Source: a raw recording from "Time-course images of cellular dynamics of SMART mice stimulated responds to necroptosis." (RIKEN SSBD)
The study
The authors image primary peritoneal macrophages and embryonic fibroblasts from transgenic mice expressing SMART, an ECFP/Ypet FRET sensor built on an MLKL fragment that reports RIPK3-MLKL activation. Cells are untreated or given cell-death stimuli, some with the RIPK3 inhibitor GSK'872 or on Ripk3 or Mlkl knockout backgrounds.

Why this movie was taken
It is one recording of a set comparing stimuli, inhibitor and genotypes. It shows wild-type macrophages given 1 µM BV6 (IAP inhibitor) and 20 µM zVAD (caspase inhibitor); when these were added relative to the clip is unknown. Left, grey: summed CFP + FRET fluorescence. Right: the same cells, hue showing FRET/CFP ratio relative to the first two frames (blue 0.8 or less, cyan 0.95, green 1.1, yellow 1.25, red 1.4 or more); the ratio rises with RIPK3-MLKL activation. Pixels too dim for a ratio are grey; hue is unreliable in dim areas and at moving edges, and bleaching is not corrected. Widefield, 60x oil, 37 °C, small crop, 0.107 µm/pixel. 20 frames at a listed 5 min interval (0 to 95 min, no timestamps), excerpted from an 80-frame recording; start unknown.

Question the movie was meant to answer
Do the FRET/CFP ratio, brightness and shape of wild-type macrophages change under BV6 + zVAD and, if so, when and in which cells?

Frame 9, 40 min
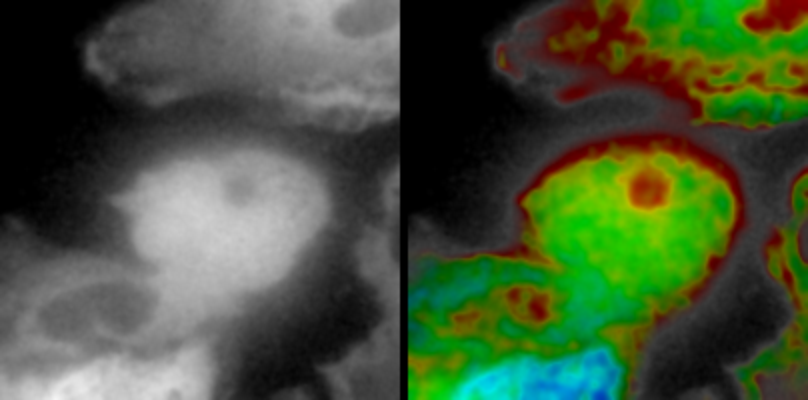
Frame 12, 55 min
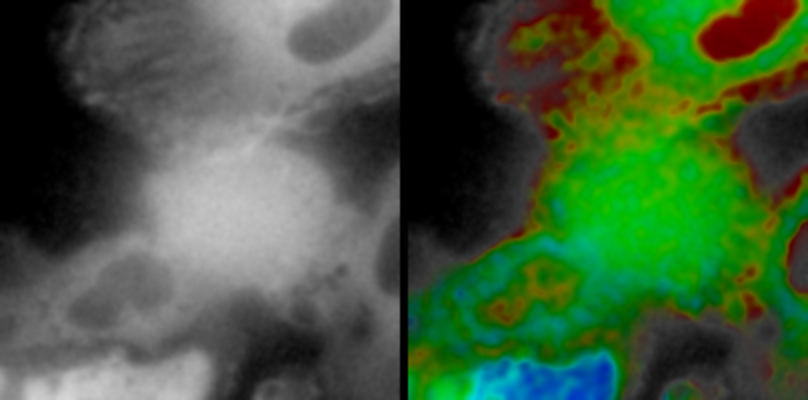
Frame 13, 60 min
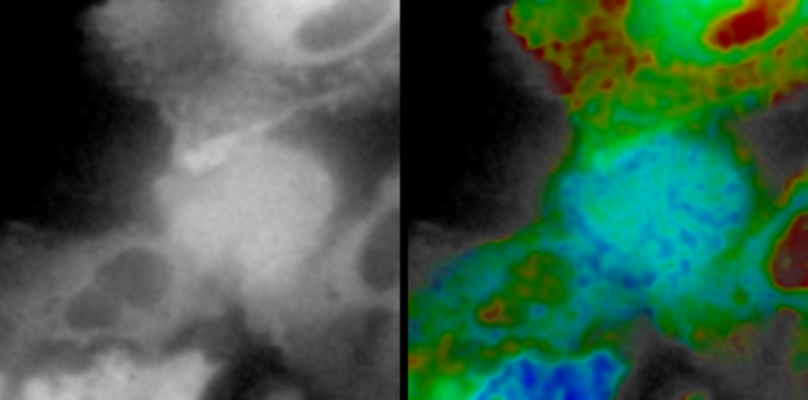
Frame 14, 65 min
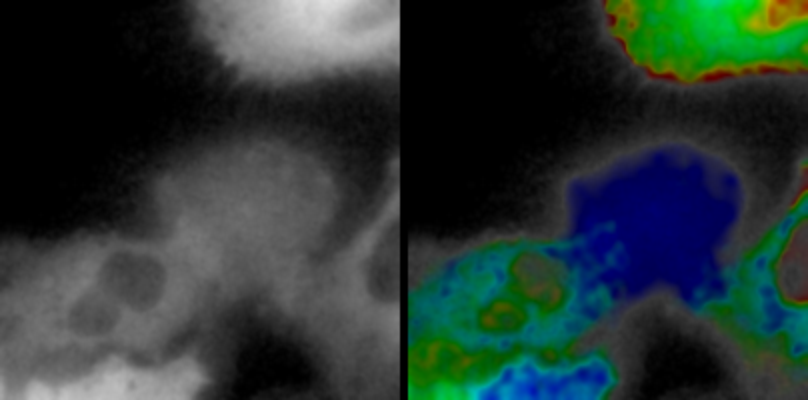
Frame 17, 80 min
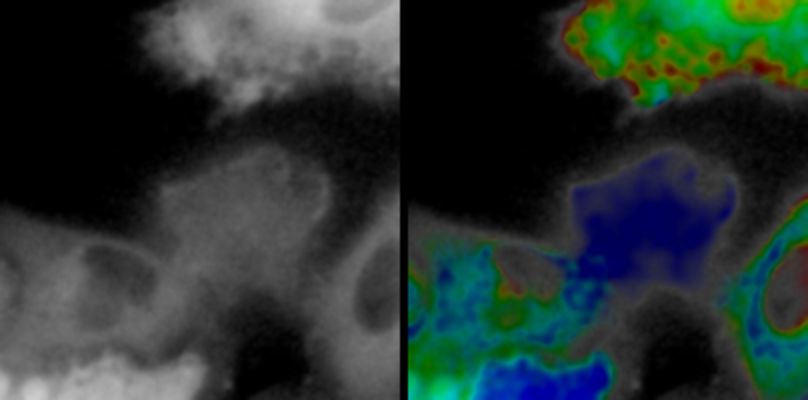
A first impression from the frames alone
FRET/CFP ratio collapses one frame before most of the sensor is lost. Frames: the cytoplasmic ratio is raised through 50 min, lower at 55 min and near or just below its starting level at 60 min, while the cell stays compact and only slightly dimmer. The steep fluorescence loss appears at 65 min. Established: SMART reports RIPK3-MLKL engagement as a rise, and a simple leak of intact sensor should lower brightness without changing the ratio much. Inference: there may be a sublytic stage in which small pores pass protons, ions or water before protein-sized leakage. This would weaken Ypet or alter the sensor's conformation. Dephosphorylation, sensor proteolysis, focus change or neighbour overlap are alternatives, although the overlying upper neighbour reads higher and would not lower a mixed ratio. In the second dying macrophage the ratio dipped only slightly before loss, so this may not be general.

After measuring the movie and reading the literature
Necroptosis sensor ratio fades before one cell empties
In one of two dying macrophages, the necroptosis signal fell back to its starting level about five minutes before most of the sensor was lost; simple leakage does not readily explain this, but the cause is untested and the other cell barely showed it.

The tests that would settle this could not be run: raw CFP and FRET channels, direct Ypet excitation, a pH reporter, an impermeant dye and faster sampling are all absent. The count is small too. A deep collapse of the ratio before sensor loss is seen in 1 of 2 dying macrophages.

In that cell the order is clear. The necroptosis reading rises and holds, then falls while the cell is still bright. Core ratio is 1.20 at 50 min, 1.09 at 55, 0.96 at 60 and at or below the 0.8 display floor at 65; brightness is 0.63, 0.64, 0.61 and 0.25. The fall is uniform and far exceeds the drift of the bright neighbour. A block scan finds no equal drop at near-constant brightness in six movies; the nearest is -0.18 in one GSK'872 movie.

Several measurements limit it. Neighbours reach onto or against the cell in exactly these frames, then withdraw. Margins that look uncovered have dimmed 17-19% by 60 min, so leakage may have begun. Splitting the signal requires an assumed starting ratio: in the core, FRET falls 8-16% and CFP rises 5-15%, but at the margins CFP falls 8-10% while FRET falls about 25%. Intact sensor leaking over a constant residue would not do this, and the neighbours' light reads higher. A mixture of heavier loss, changing residue and overlapping light in this widefield view is not excluded.

The second dying cell speaks against a general rule. Its ratio slips only from 1.36 to 1.31, with both channels falling about 10%, before it empties; display clipping may hide part of that fall. Its nucleus fills gradually, whereas in the first cell the dark nuclear spot disappears as the fall begins.

The source paper, PMC9722793, already reports that the ratio rises and then abruptly declines, and suggests release of the sensor through the ruptured membrane. The nearest earlier result, PMC6203740, shows the same sensor's ratio falling before SYTOX entry, in uncoupler-induced necrosis. What is left as new is the order of events in one necroptotic macrophage. Lysosomal leakage before rupture and the pH and halide sensitivity of YFP acceptors make a change in the cytosol plausible, but nothing here separates acid, ions, proteases or sensor relaxation. Small sublytic pores were not observed.

My judgement for this cell: real loss of energy transfer before bulk escape, about 50%; leak plus mixing, about 30%; the rest rendering or timing. It is a lead for a raw-channel check, not a result.

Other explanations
1. Leak plus CFP-rich residue plus neighbour light hiding dimming (about 30%). For: lamella present in frames 12-13 and gone at 14; rim dims 17-19%; residue is CFP-rich. Against: subtracting a constant residue still leaves F falling more than C; neighbour light nearby reads R 1.14-1.24 and would raise a mixture; by hand estimate (r0=1, residue ratio 0.5) an unchanged sensor would need about 85% loss hidden by overlay of S about 0.33 across the cell. A residue that grows, or patchier overlay, is not excluded.
2. Sensor relaxation through dephosphorylation or disengagement (a sub-cause of real FRET loss). For: ratio returns to about its start. Against: it then drops to 0.8 or less, though that frame is mostly residue.
3. Linker cutting by released cathepsins (a sub-cause). For: lysosomal leakage before rupture is published. Against: no direct evidence.
4. Nuclear filling or swelling (minor). Explains local brightness change, not a uniform ratio fall.
5. Excerpting, projection or rendering (about 10%). Widefield light mixes cells in depth, so overlay (rival 1) is the real risk. No averaging is stated beyond light smoothing. Per-frame background subtraction is a possible source, since background shifts here; but an offset large enough to lower a bright cell by 20% should lower the dimmer lower-left cell (S about 0.28) much more, and it moves only 1.05 to 1.03 over frames 11-13. The excerpt hides stimulus time and other cells, not the order within the clip.
6. Delay between channel exposures during rupture (about 5%). Against: the fall is already present at frame 12 with no core brightness drop.

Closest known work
Nearest: PMC6203740 (opened): same sensor in L929; in CCCP-induced necrosis the ratio 'rapidly decreased over time even prior to SYTOX positive staining'. Same: ratio loss before membrane permeabilisation. Differs: uncoupler, no preceding rise. Its Fig 3a plots ratio with SYTOX in TNF+zVAD necroptosis and may already show the order; I could not see it.
PMC9722793 (opened; source): same cells and stimulus, reports the abrupt decline. Differs: suggests sensor release, and does not order the fall against intensity loss in the passages read.
Left as new: only that order, in one necroptotic macrophage.
PMC6551708 (passages): HMGB1 leaves the nucleus before plasma membrane rupture.
PMC10782024 (passages): lysosomal permeabilisation precedes rupture in necroptosis (HT-29); cytosolic acidification suggested, not shown in the passages read.
PMC6294780 (passages): in macrophage pyroptosis LysoTracker fades 6-9 min before Sytox entry.
PMC5607329 (passages): YFP acceptors are halide- and pH-sensitive.
PMC8471286 (seen in search only): pH artefact in YFP-based FRET sensors.

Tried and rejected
- Bleaching or field drift: bright bottom cell falls only 0.02 over frames 11-13.
- Focus and saturation: texture stable, no saturated pixels after frame 5.
- Dim-pixel hue bias: dim nuclei and rims read high, even in untreated cells, opposite to the collapse.
- Overlay by the upper neighbour lowering the ratio: its light reads higher.
- Leak over a constant CFP-rich residue: does not give a larger F than C loss.
Came out against my reading:
- Repeat in the second dying cell: not supported. From frame 19 to 21 S fell 11% and R 3% (4% from frame 20), then S fell 86% in one interval.
- Sharp nuclear filling in both cells: only partly. In Fig1e the nucleus/cytoplasm brightness ratio rises gradually, about 0.50 to 0.77 over frames 17-21.
- CFP rise everywhere: not found; C falls 8-10% at uncovered rims.
- Searches for measured cytosolic pH before rupture in necroptosis found none; titles and abstracts only.

